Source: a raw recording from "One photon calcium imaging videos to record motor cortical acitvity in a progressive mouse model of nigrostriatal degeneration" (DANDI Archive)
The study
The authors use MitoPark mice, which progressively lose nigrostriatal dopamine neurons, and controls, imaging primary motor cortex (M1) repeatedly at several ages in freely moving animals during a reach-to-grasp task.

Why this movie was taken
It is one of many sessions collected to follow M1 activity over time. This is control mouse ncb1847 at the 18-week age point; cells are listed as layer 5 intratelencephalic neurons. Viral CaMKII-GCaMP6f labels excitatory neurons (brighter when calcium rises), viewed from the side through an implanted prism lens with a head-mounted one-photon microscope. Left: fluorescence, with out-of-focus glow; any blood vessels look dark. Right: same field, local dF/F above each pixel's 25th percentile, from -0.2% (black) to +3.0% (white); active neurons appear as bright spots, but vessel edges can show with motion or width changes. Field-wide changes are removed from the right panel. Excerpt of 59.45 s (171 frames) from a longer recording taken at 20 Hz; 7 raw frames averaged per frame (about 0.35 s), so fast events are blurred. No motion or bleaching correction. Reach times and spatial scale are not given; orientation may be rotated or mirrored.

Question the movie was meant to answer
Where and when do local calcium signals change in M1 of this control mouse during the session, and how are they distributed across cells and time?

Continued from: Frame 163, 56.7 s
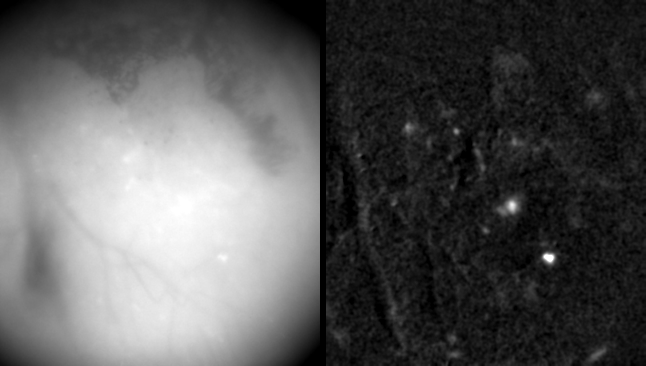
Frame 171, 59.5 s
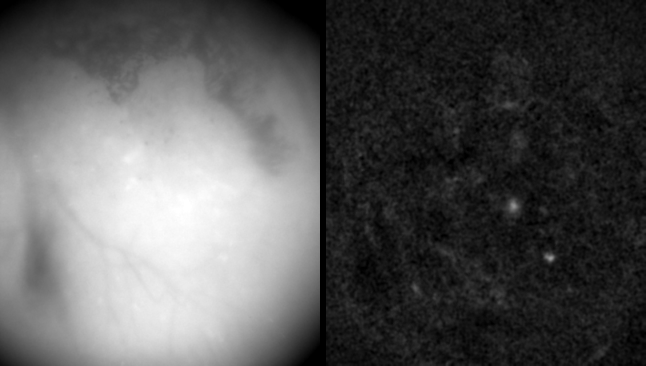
M1 is ending this episode by tapering: the two dominant neurons wind down together and no broad new set replaces them. The compact cell still looks saturated in the dF/F view until about 57.7 s, but beneath that ceiling its signal was already falling at the start of this stretch and is now less than a third of its value at 56.7 s; it has almost lost its distinction in raw fluorescence. Its round neighbour, also past its peak, declined more gently, and the two are now about equal. Declines lasting over two seconds outlast typical GCaMP6f clearance, so their firing probably slowed rather than stopped abruptly. Both began to fall at nearly the same time, which could reflect fading common drive, though two cells cannot show this.

Vessel edges and the streaks near the brightest raw-fluorescence cells had largely gone by 57.7 s, supporting displacement. The side lobe of the round neighbour faded too, but it had appeared before the edges reversed, so a brief signal in an adjacent cell or dendrite is likelier than displacement. A weak, hazy source above that neighbour has lasted since 58.4 s, probably a defocused neuron. The small spot low in the field, seen only now, and the faint trace along a vessel remain uncertain.

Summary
Layer 5 intratelencephalic neurons integrate cortical and thalamic input, under dopamine modulation, and send motor signals to cortex and striatum. Their spikes admit calcium, which GCaMP6f reports and pumps and exchangers clear. Here, small, changing sets of neurons were active against a mostly quiet field. About ten sources were active at 0 s and about a dozen near 4 s, among the broadest activity of the excerpt. After tissue motion at 6.3 s, a different set joined in steps and largely replaced them. Activity then narrowed, with lulls near 13 and 18 s and scattered turnover until about 25 s. Two cells dominated from about 26.6 to 30 s. Another broad, stepwise recruitment followed at 31.5 to 33.2 s, then a relay among fewer cells. A compact soma joined during a held displacement and stayed bright when the tissue returned at 37.4 s. A border pair took over at 39.5 s, one of them the elongated cell that dominated near 27 s. After near-silence at 48.6 s, about seven sources appeared by 49.7 s, followed by more. This narrowed to two neurons that peaked near 56 s and tapered by 59.5 s.

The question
The movie answers this partly. Local calcium rises were compact, sparse and scattered, mostly in the central field and below the dark tissue border, with repeated activity around the brightest raw-fluorescence cells. Of roughly 80 sites that became active, typically about five were on at once (usually two to ten), and onsets were often staggered; durations ranged from under a second to several seconds. By the same measure two other control excerpts, one from this mouse at 16 weeks, had typically about two and eighteen sources on, so this sparseness is not a fixed control value. Frames at 0, 10.5, 37.4 and 59.5 s show changing active sets with little motion; 31.5 s shows activity mixed with displacement. Without reach times, no signal can be assigned to reaching. Removing field-wide changes hides global activity, and tonic firing could be absorbed into baseline. One control excerpt cannot show a dopamine effect.

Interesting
1. New transients clustered within about a second of tissue motion near 6.3, 31.5 and 49.7 s, but few or none at 11.5, 17.1 or 25.2 s. Shift size did not predict this: those at 31.5 and 49.7 s were much smaller than that at 25.2 s, and activity was broad near 4 s without a new shift. Recruitment may depend on movement type or behavioural state. Confidence is moderate for the clusters, low for the cause. Motion-corrected traces could be aligned to limb video and head acceleration across many events.

2. Neighbouring sources sometimes rose close together but stayed active for different times, as in the border pair from 39.5 s, whose onsets were about 0.7 s apart. Common input may start firing while local inhibition or intrinsic properties set its length. Confidence is moderate that these are separate cells, since a faint bridge joins them, and low for the mechanism. Two-photon imaging with source separation, then paired recordings, could test it.

3. A source at the lower end of the large dark band appeared at the same place near 31.5, 37.4 and, more weakly, 44 s. It outlasted vessel edges the first two times, but the tissue was almost at rest the third. It is probably a repeatedly active neuron, not one tied only to movement; its vessel-side position keeps confidence low. Registered recordings could test whether it recurs with matched movements beyond chance.

